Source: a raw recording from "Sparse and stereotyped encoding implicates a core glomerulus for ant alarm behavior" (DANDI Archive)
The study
The authors image odour-evoked calcium responses in the antennal lobe, the brain's first smell centre, of living clonal raider ants (Ooceraea biroi). They ask how alarm pheromones are represented across its glomeruli, and how alike this is between individuals.

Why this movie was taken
It is one of many recordings in which ants receive alarm pheromones, general odorants or paraffin oil (negative control); this ant belongs to the unilateral alarm pheromone set. A worker, 92-99 days into adulthood, expresses GCaMP6s in olfactory sensory neurons (ObirOrco-QF2, 15xQUAS-GCaMP6s; ie1-DsRed is also inserted), whose axons end in glomeruli; brighter means higher calcium. The alarm pheromone 6-methyl-5-hepten-2-one (48%) is given from 2.3 to 7.3 s. Right antennal lobe; up is lateral, right anterior, though the picture may be rotated or mirrored. Left: fluorescence. Right: rise over the first two volumes, black 0% or less to white +150%; falls are not shown. Maximum projection of 8 of 33 planes, 15 µm apart (35-140 µm deep), so depth is lost. 40 volumes, about 1.2 s apart, 0-47.18 s; 0.385 µm per pixel. Sideways movement is corrected; depth drift and bleaching are not, and movement can cause speckle, patches or bright edges at right.

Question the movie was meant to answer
Does calcium in the antennal lobe change when this odour is given, and if so where, when and for how long?

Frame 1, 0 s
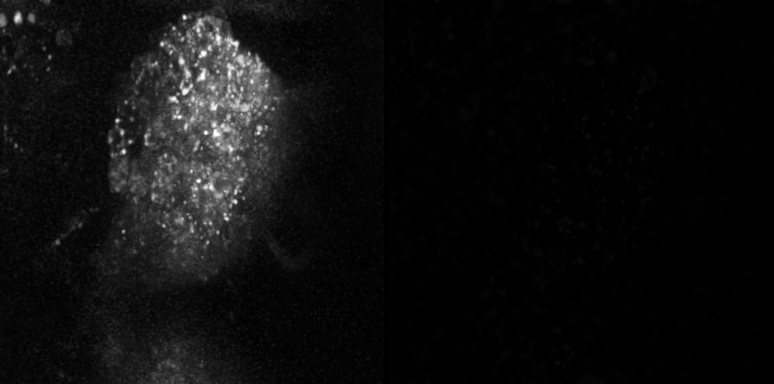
The antennal lobe is waiting, at rest, for an odour. Olfactory sensory neurons in the antenna send axons here, and in insects generally those expressing the same receptor converge on one glomerulus, where they synapse onto projection neurons and local interneurons. Clonal raider ants have about 500 glomeruli, so an odour's identity can be encoded by which ones become active. When odour opens receptor-Orco channels, spikes travel to the axon terminals and voltage-gated calcium channels open. GCaMP6s reports that calcium entry, so the signal is sensory input to the lobe rather than the output of projection neurons.

Before 6-methyl-5-hepten-2-one arrives at 2.3 s, the terminals already give enough resting fluorescence to outline the lobe. Along its posterior edge, rounded compartments are probably individual glomeruli, while elsewhere overlapping depths blur their borders. The many bright puncta may be axonal varicosities or sensor-rich aggregates; their brightness alone does not show activity, since expression level contributes too. The near-black rise map is expected because this volume helps define the baseline, so it does not prove the neurons are silent. The test is whether the alarm pheromone recruits a few glomeruli or many, and how long their calcium stays raised.

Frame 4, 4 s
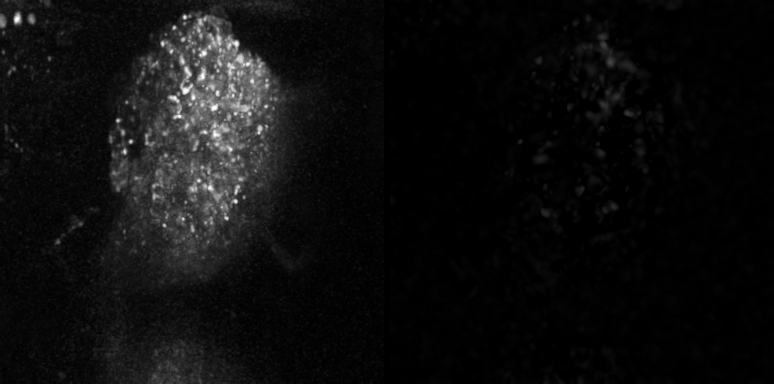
The sensory terminals show no clear odour input yet, although the valve for 6-methyl-5-hepten-2-one opened at 2.3 s. The rise map stays nearly empty at 1 s. A small lateral patch appears in the 2 s volume, around odour onset, followed at 4 s by a faint, broken band through the lateral lobe and scattered spots medially. Receptor-Orco channels and GCaMP6s are fast enough to give a rise within one volume, but the odour must first travel to the antenna, so a rise at valve opening would be surprisingly early.

The pattern fits odour input poorly too. If sister axons converging on one glomerulus fired together, that compartment should brighten as a compact whole, yet these spots are small, dim and widespread, and the lateral lobe as a whole is no brighter than at the start. The lobe's puncta also change shape between volumes, so the tissue has probably shifted slightly in depth, creating some false rises. The lateral patch could still be real input; persistence in one compartment would strengthen it.

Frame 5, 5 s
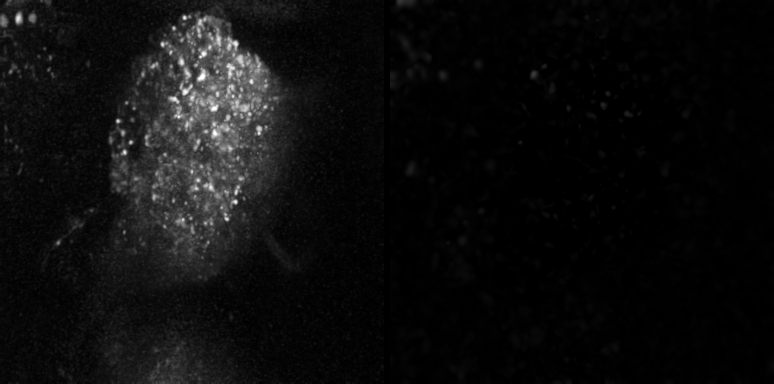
The sensory terminals have not sustained a glomerular response, although the valve for 6-methyl-5-hepten-2-one stays open until 7.3 s. The lateral band has almost vanished in one volume, leaving only isolated specks in the lobe, so the lateral patch now looks more like movement than odour input. Receptor neurons can adapt within seconds, but GCaMP6s usually releases calcium slowly, and a true rise should leave some afterglow in the same compartment.

Depth movement explains more. The lobe's puncta have rearranged, the strand beyond its anterior-medial side is slightly clearer, and faint rises now appear in tissue posterior to the lobe rather than in a glomerulus. The lateral, central and medial lobe all lose about 5% of their fluorescence together in this one volume. A drop shared by so many glomeruli suggests a small focus change, perhaps with bleaching, rather than inhibition of chosen inputs. Because any drop cancels a rise and shows as black, a weak response could still be hidden. So far, no compartment qualifies as odour-activated.

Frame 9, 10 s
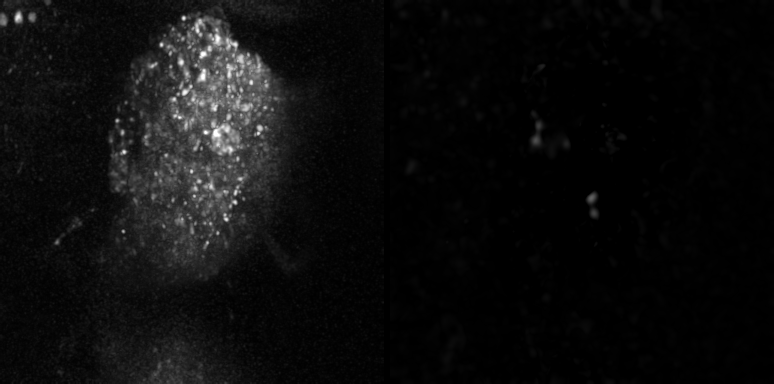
Sensory axons of one rounded anterior-central glomerulus have begun to take in calcium, the first convincing response to 6-methyl-5-hepten-2-one. The compartment, about 11 µm across, brightens together from 6-7 s in raw fluorescence, as expected if sister axons sharing a receptor converge on one glomerulus. By 10 s it has gained about a quarter relative to the rest of the lobe. Its proportional rise still looks faint because the compartment had dimmed by 5 s, so new calcium must first make up that loss.

Smaller sites rise as well: a medial pair of spots at 6 s and a posterior-central cluster from 7 s, both persisting in the same positions. They are weaker candidates, because each covers only a fraction of a glomerulus and could be puncta shifting through focus.

Most of the lobe does not brighten, so the input looks sparse. The signal outlasts valve closure at 7.3 s, through lingering odour, continued firing or slow GCaMP6s decay. The onset about 4 s after valve opening suggests that the odour arrived late; a similar clonal raider ant set-up had a 3 s delivery delay (PMC11265976).

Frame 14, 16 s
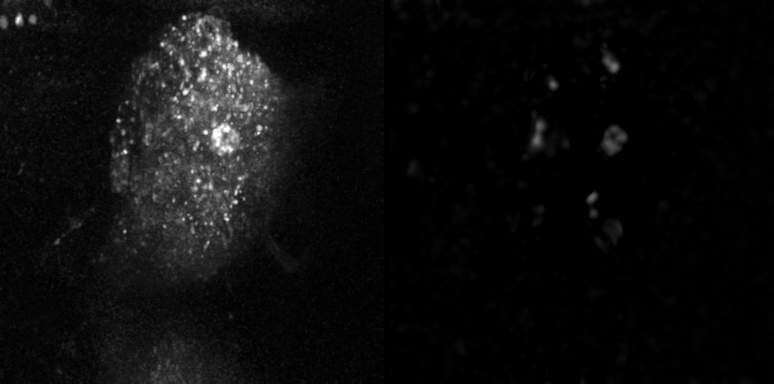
Sensory axons are still driving calcium up in a few compartments, almost 9 s after the valve closed. The anterior-central compartment shows as an incomplete ring in the rise map at 11 s, then fills in and keeps brightening to 16 s, in raw fluorescence too, while its neighbours do not. By 16 s it has gained about 60% relative to the rest of the lobe. That is strong evidence for one glomerulus whose converging axons respond together. Its patchy interior probably reflects clustered terminals.

The medial pair holds steady and the posterior-central cluster strengthens. More sites join in turn: a faint rounded compartment medial to the pair from 11 s, glomerulus-sized and so a second possible response, an anterior-lateral spot clear by 15 s, and a small posterior-lateral one at 16 s. Slow GCaMP6s decay could prolong a signal but cannot explain these continuing rises. Lingering odour with prolonged receptor firing could, and staggered onsets might reflect different receptor sensitivities. Slow depth drift could also reveal compartments late, especially the small sites, though most puncta hold their places. The input remains sparse.

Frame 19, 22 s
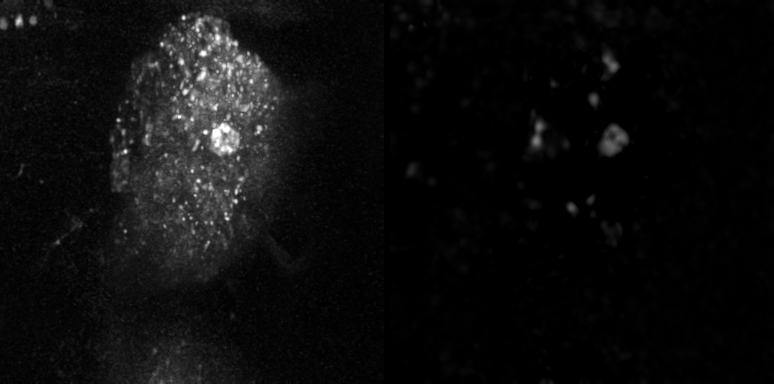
Sensory axons of the anterior-central glomerulus are probably still accumulating calcium, about 15 s after the valve closed. Its rise deepens and spreads until most of the compartment is filled by 22 s, and it becomes the brightest unit in raw fluorescence. Since GCaMP6s decay could only dim it, odour lingering on the antenna or prolonged firing would have to maintain the input. The posterior-central cluster and anterior-lateral spot hold roughly steady.

Elsewhere the pattern turns over: the medial pair, its rounded neighbour and the posterior-lateral spot fade, while new spots appear between the anterior-lateral spot and the glomerulus, and beside the pair at 19 s. Many raw puncta dim or rearrange too, and a faint rise sits outside the lobe, which points to depth drift. I gave staggered recruitment too much weight earlier; the small sites are probably puncta moving through focus. Drift could also inflate the glomerulus's slow climb, though its coherent shape still favours real input.

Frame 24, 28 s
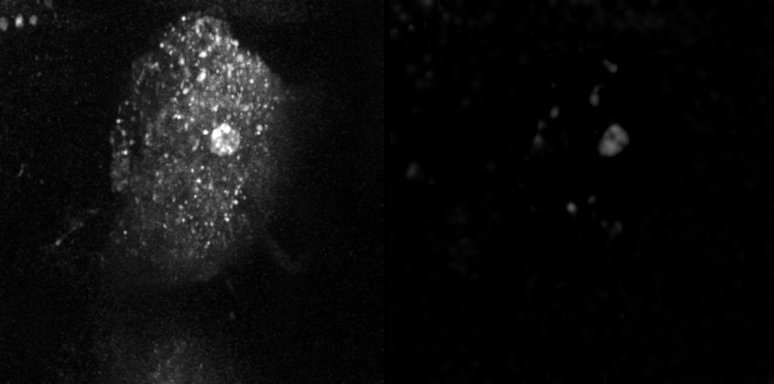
Sensory axons of the anterior-central glomerulus are holding calcium high about 20 s after the valve closed, but the climb has levelled off. The compartment gains its last few per cent by about 25 s and then keeps its rise, so calcium entry and clearance are probably near balance. GCaMP6s decay alone should have dimmed it by now; odour lingering at the antenna or prolonged receptor firing could supply the input.

The posterior-central cluster instead fades gradually to a faint trace, and the anterior-lateral spot shrinks, while the spot between it and the glomerulus and those beside the medial pair change less. The faint rounded compartment medial to the pair also lingers. If the cluster's rise was real, its input ended sooner. However, a new speck appears lateral to the cluster at 28 s as puncta rearrange, so drift remains possible. The glomerulus, about 11 µm across, is narrower than the 15 µm plane spacing, so it may be sampled by a single plane, and a stable focus shift could also prolong its apparent rise. No new glomerulus joins.

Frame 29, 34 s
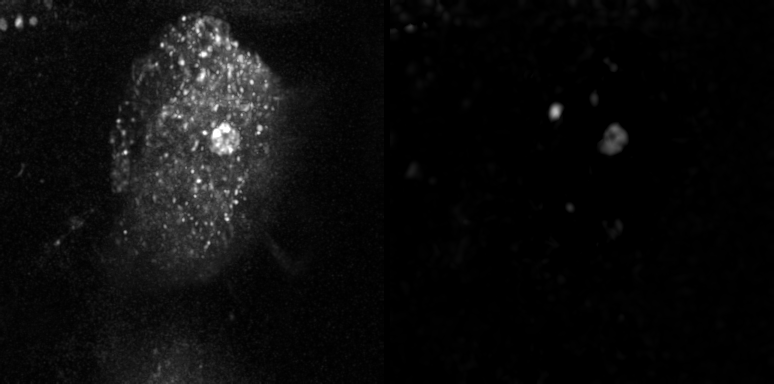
Sensory axons of the anterior-central glomerulus are still holding calcium raised almost 27 s after the valve closed. The compartment keeps its shape and most of its rise, with at most a slight dimming by 34 s, so calcium entry probably still nearly matches clearance. Odour lingering at the antenna or persistent receptor firing could sustain it, though a stable focus shift remains possible.

The smaller sites are dying away: the posterior-central cluster has all but disappeared by 34 s, and the spots near the anterior-lateral edge and beside the former medial pair weaken. If these were odour inputs, they ended well before the glomerulus's.

The speck lateral to the cluster instead flares at 29 s, drops at 30 s, then climbs to the strongest proportional rise in the lobe. It is much smaller than the glomerulus, and such a late, uneven onset fits a punctum moving into focus better than odour recruitment. Spontaneous firing in a few terminals cannot be excluded.

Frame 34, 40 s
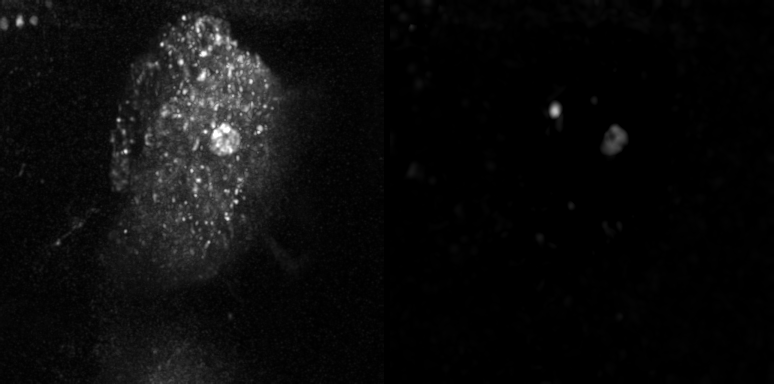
Sensory axons of the anterior-central glomerulus still hold calcium near its plateau almost 33 s after the valve closed. Its proportional rise dims slightly and its margin shrinks a little by 40 s, but the compartment loses only about 3% of its raw fluorescence in this interval, as does the rest of the lobe. The shared loss is better explained by bleaching or slow drift than by calcium clearance, so the response has not clearly begun to wane. A plateau this long far outlasts GCaMP6s decay, so lingering odour or continued receptor firing would have to supply calcium.

The small sites continue to fade: the spot lateral to the glomerulus is nearly gone, and only traces remain beside the former medial pair. The posterior-lateral speck peaks at 36 s and has lost about a quarter of its rise by 40 s. Such a change fits a punctum drifting through focus, although firing in a few terminals remains possible. No other glomerulus is recruited.

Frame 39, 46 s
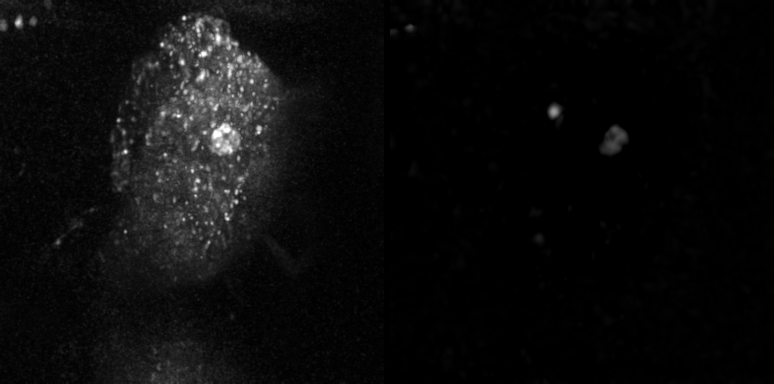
Sensory axons of the anterior-central glomerulus still hold calcium raised at 46 s, almost 39 s after the valve closed, with no clear sign of recovery. The compartment keeps its rounded outline and remains the brightest unit in raw fluorescence. Its proportional rise dims slightly, but relative to the rest of the lobe it is as bright as it was 20 s before. Calcium entry therefore probably still matches clearance, and bleaching or drift would explain the slight dimming.

The posterior-lateral speck weakens further; its late onset and steady loss argue against odour recruitment. The spots beside the former medial pair nearly disappear, and two faint posterior-medial spots are too weak to count as responses.

One glomerulus is therefore the only strong candidate for odour input: it brightened from 6-7 s, levelled off around 25 s and had not recovered by 46 s. Unshown planes could hold others, and without a paraffin oil trial here, odour specificity remains untested.

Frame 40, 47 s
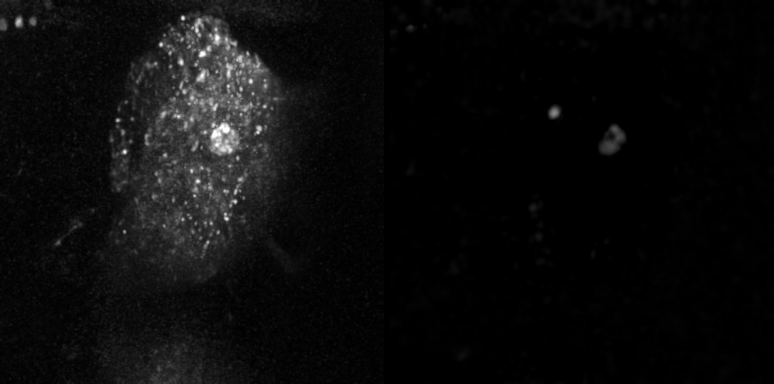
Sensory axons of the anterior-central glomerulus still hold calcium above baseline when the recording ends, about 40 s after the valve closed. The compartment remains the brightest unit in the lobe, with its clustered terminals in the same arrangement. Its proportional rise is only marginally dimmer than at 46 s, no more than the flicker between volumes, so this step shows no recovery.

The posterior-lateral speck shrinks and dims more clearly, while the faint posterior-medial spots break into a different scatter as nearby puncta shift slightly. Such turnover within one volume fits small tissue movement better than new receptor input.

The recording therefore ends before the glomerulus returns to baseline, leaving the full duration of its response unknown. Odour lingering at the antenna and prolonged receptor firing remain the likeliest sources of its calcium, but this movie cannot separate them or fully exclude a lasting focus shift.

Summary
Olfactory sensory neurons carry odour information from the antenna to the antennal lobe. In insects generally, axons sharing a receptor converge on one glomerulus, and GCaMP6s reports calcium in their terminals. At 0 s the terminals showed only resting fluorescence. Faint rises at 2-5 s were scattered and brief, more like tissue movement than odour input. From 6-7 s, about 4 s after the valve opened, an anterior-central glomerulus about 11 µm across brightened. It filled in as a rounded unit, climbed until about 25 s and then stayed up to 47 s, about 75-80% brighter relative to the rest of the lobe than at the start. Its small later dimming matched the dimming of the whole lobe, so recovery was not shown. A medial pair of spots and a posterior-central cluster rose at 6-7 s, but the pair had largely faded by 22 s and the cluster by 34 s. A fainter rounded compartment medial to the pair rose from about 11 s and had nearly gone by 40 s. A posterior-lateral speck rose only from 28-29 s, probably a punctum moving into focus. Continuing input, from lingering odour or prolonged receptor firing, would best explain a signal outlasting GCaMP6s decay.

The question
The movie answers largely yes. Calcium rises in one anterior-central glomerulus: the 10 s frame shows its early rise, 22 s its near-complete filling, and 40 and 47 s its plateau. It was recognisable from 6-7 s, levelled off near 25 s and lasted to the end, at least 40 s, so its full duration is unknown. A second trial of this odour in the same ant shows the same glomerulus rising from 6-7 s and staying up, which makes a chance focus shift unlikely. That trial also shows a faint rise near the rounded medial compartment, a weaker candidate, but not the posterior-central cluster, medial pair or posterior-lateral speck, so those are probably drift. Sparse responses fit other work on this ant's alarm pheromones (PMC11265976). Only 8 of 33 planes are projected and falls are hidden. Without a paraffin oil trial, air flow or other trial-locked causes are not excluded.

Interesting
First, the glomerulus climbs for about 18 s after the valve closes and does not clearly decay. In flies, strong odour prolongs receptor firing, and lingering odour could not be told from intracellular signalling (PMC4994068). I am fairly sure of the time course, unsure of its cause. Measuring odour at the antenna, recording from sensilla and repeating with shorter pulses would separate these, with longer full-depth recordings to catch recovery.

Second, a small zone inside the glomerulus rises less than its surroundings, visible by 16 s and lasting to 47 s. Its resting brightness is close to the glomerulus's average, so an unusually bright resting punctum is not a good explanation. In the second trial the centre instead rises most, so a true unresponsive subcompartment is unlikely; sampling a different depth is the simpler guess. Finer depth sampling would test it.

Third, the surrounding lobe loses about 16% of its fluorescence by 22 s and 23% by 47 s, and dims similarly in the second trial. Presynaptic inhibition, known in other insects, could lower terminal calcium, but a loss shared across the lobe fits bleaching or drift better. Mapping falls, adding a calcium-independent reference, running paraffin oil trials and blocking GABA receptors would test this.

